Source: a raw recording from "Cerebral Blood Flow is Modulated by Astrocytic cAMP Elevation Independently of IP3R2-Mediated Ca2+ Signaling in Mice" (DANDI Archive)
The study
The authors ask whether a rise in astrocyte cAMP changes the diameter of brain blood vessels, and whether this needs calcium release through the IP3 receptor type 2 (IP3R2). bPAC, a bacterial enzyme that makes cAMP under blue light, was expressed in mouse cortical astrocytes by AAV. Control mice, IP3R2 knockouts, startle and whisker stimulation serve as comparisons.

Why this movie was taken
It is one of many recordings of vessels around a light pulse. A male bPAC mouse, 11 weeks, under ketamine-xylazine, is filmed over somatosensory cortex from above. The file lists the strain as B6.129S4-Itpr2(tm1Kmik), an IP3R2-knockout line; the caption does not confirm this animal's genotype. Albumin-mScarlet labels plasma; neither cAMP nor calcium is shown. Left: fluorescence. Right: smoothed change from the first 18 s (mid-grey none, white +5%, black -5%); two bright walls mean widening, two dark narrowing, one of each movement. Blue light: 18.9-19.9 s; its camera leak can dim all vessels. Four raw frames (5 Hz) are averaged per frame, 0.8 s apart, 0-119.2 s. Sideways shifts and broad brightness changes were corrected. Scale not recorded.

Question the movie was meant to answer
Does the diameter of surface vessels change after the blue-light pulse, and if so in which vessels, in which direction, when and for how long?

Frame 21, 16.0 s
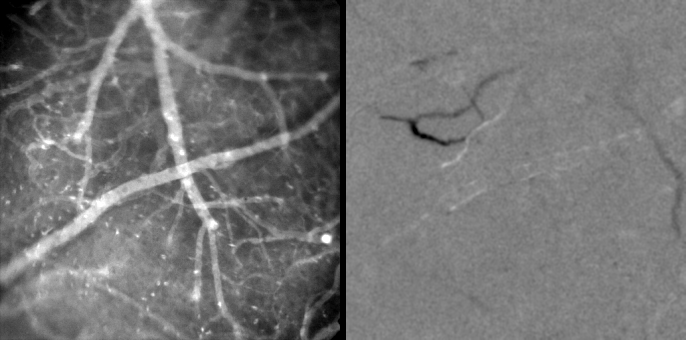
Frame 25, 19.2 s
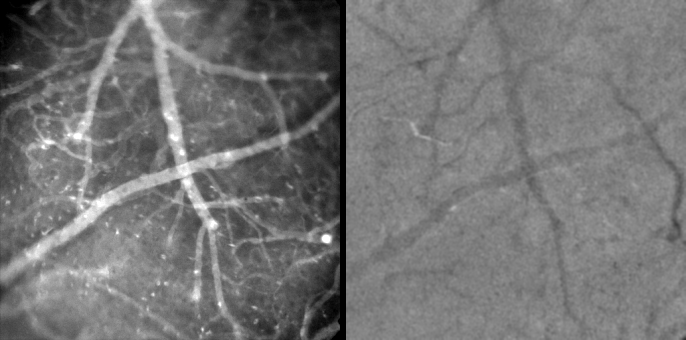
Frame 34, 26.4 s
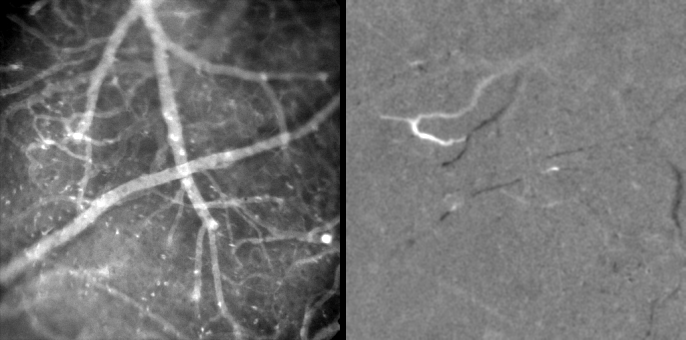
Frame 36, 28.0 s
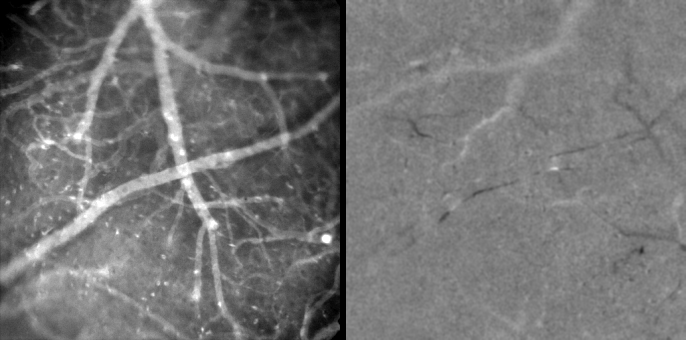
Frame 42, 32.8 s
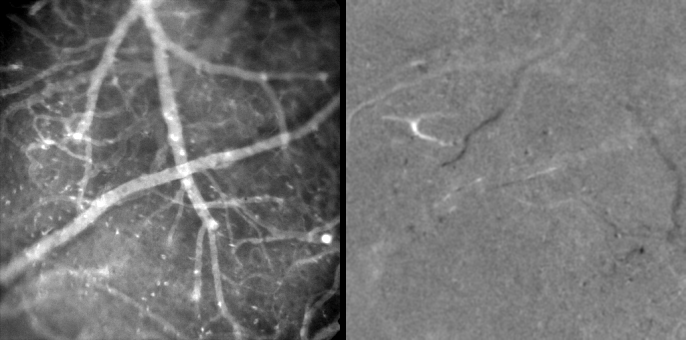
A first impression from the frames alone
A side-branch mouth changes 1-2 s after the light, before the parent vessel, and later seems to follow it. Seen: a compact bright arc appears at this branch point by 23.2 s (from about 21 s in the notes) and persists to 30.4 s, while nearby margins of the parent vessel are dark. The parent widens along its length only from 34.4 s. The same branch shows as a bright fork at 44.0-57.6 s, with the widened parent, and as several short dark lines at 88-119 s, with the narrowed parent. Inference: the branch ostium may respond first to the light, and dilation could then be conducted upstream into the parent. Dilation starting deeper and spreading up to surface arterioles is known from sensory stimulation. Plasma filling the mouth, or direct light relaxation of smooth muscle, could also explain it.

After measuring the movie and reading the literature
Local artery bulge after light, not repeated
One edge of a brain-surface vessel bulged out beside a side branch a second or two after a light pulse and had almost shrunk back before the whole vessel widened, but it did not repeat at that spot in the one other trial of the same mouse, so it may be chance local wall movement and there is no sign that it started the later widening.

What could not be tested comes first. There is no no-light recording of this field, no second trial with the 1 s pulse, and no depth-resolved diameter. The clip holds 18 s before the light. The one same-mouse trial came out against a repeat.

The event is real in the pixels of this clip (1 of 1). Where a thin branch leaves the oblique vessel, the lower wall moved outward from 20.8 s, peaked at 24.0 s (+0.76 px on about 12 px, SD 0.17) and was nearly back by 30.4 s. Neighbouring spots that react to light jump during the pulse and decay; the arc rises over seconds and slides along the wall. The parent narrowed (-0.30 px at 28.8 s) and then widened (half-rise 32.4 s). Whether the branch itself widened is untested, because my branch measure misses even the fork that is visible later.

Conduction from this mouth into the parent is not supported. The bulge had mostly gone before the parent widened. The parent's half-rise shows little dependence on distance from the mouth; it runs right to left in both trials, by one or two frames. In the same mouse's 0.2 s trial (0 of 1 repeat) the mouth narrowed to -0.57 px and widened with the parent.

Whether the bulge itself was caused by light is less clear. The spot bulged again 58 s after the pulse, and a neighbouring point rose at 15.2 s, before it. Focal rises are frequent in the four bPAC clips: 3 before the pulse, 3 within 6 s and 24 later, so about 1.5 would be expected in that window. Against my reading, this was the largest rise at the spot, none was detected at exactly x203 before the pulse, another site rose just after light in the 0.2 s trial, and early focal rises occurred in 3 of 4 bPAC clips but 0 of 2 controls. The controls had few focal rises at any time, and different vessels were traced. I hold focal vasomotion at about 50% and a local light response at about 20%.

Cause and cell type are untested. Nothing is claimed beyond this vessel in this mouse. The nearest paper I opened reports poorly synchronised wall sites along mouse pial arterioles (PMC10942987). Light alone can dilate arterioles in naive mice (PMC5290324). What is left as new is one unrepeated bulge. A one-photon projection cannot separate wall movement, focus and overlapping vessels, though averaging could not create a 9 s event. That the vessel is an artery is inferred; scale and genotype are unconfirmed; the source paper was not readable, only its record.

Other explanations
(a) Light- or cAMP-triggered local early relaxation, with no spread from this mouth: about 20%. For: 1-2 s onset; focal rises within 6 s in 3 of 4 bPAC and 0 of 2 control clips. Against: 0 of 1 repeat at the site; the excess does not exceed chance; different vessels and sizes were traced.
(b) The reader's version, ostium first and dilation conducted into the parent: about 5%. Against: the bulge had mostly gone before the parent widened; half-rise times barely depend on distance from the mouth (rho 0.14) and run right to left (31.7 to 32.7 s; 29.4 to 30.9 s in the 0.2 s trial). This gradient is only 1-2 frames, so it excludes a slow wave from the mouth, not a fast one.
(c) Direct photodilation: about 7%. For: known in naive mice under ketamine-xylazine (PMC5290324). Against: the parent narrowed first; 0 of 2 control clips showed an early focal rise. Light energy is unknown.
(d) Plasma filling, focus, or sideways movement of the thin branch under the wall: about 14%. For: one wall only; branch centre shifts 0.16 px briefly (SD 0.04). The branch measure cannot settle this.
(e) Light-induced fluorescence change: about 4%. For: nearby static spots do so, and an added bright object would also shift a half-maximum edge. Against: slow rise, sliding position, later recurrence.

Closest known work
Nearest, opened: PMC10942987. Same: spontaneous vasomotion along mouse pial arterioles, with neighbouring wall sites correlated (R at least 0.3) only over 17.5-27.5 micrometres. Different: two-photon, no light stimulus, no branch mouth. Our widths also share a vessel-wide part (correlation about 0.5-0.6 at long range), and scale is unknown, so extents cannot be compared. What is left as new is one focal bulge beside a branch after light, unrepeated.
PMC8270975 (opened): dilation onset order varies between cortical arbors; sensory stimulus, averaged trials.
PMC7481125 (opened): retrograde pial dilation; haemoglobin response about 1.6 mm/s; sensory stimulus.
PMC5290324 (opened): blue light alone dilates arterioles in naive mice.
PMC10487464 (opened): same plasma label and macroscope approach; spontaneous arteriole diameter changes; no direct light effect excluded.
PMC6971292 (opened): precapillary sphincters at deeper, smaller branch points.
PMC12634987, PMC7935492: abstracts only.

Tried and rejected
My first filing said the branch shows no widening and that the arc recurs 'without light'. The branch measure failed its positive control, and the recurrence is 58 s after the pulse; both are narrowed. My first focal-event counts for other animals included tracking jumps and, in rec_16130186, a trace that left the vessel; a check replaces them with a jump filter and a corrected trace. The junction ratios in a check are noisy (some negative or above 1) and the early spot at (75,110) may be a light-reactive spot; neither is used as evidence. One script failed on a library argument. Both registrations gave zero shift. Positions along a vessel are correlated, so p-values from them are not used. Projection and averaging: the clip is a one-photon projection, so lateral wall movement, focus and overlapping vessels cannot be separated; four-frame averaging limits onset to 0.8 s but cannot create a 9 s event; motion correction and division by broad brightness could not easily make one local arc on one wall. Excerpting leaves only 18 s before light, too short to measure the spontaneous rate at this spot.

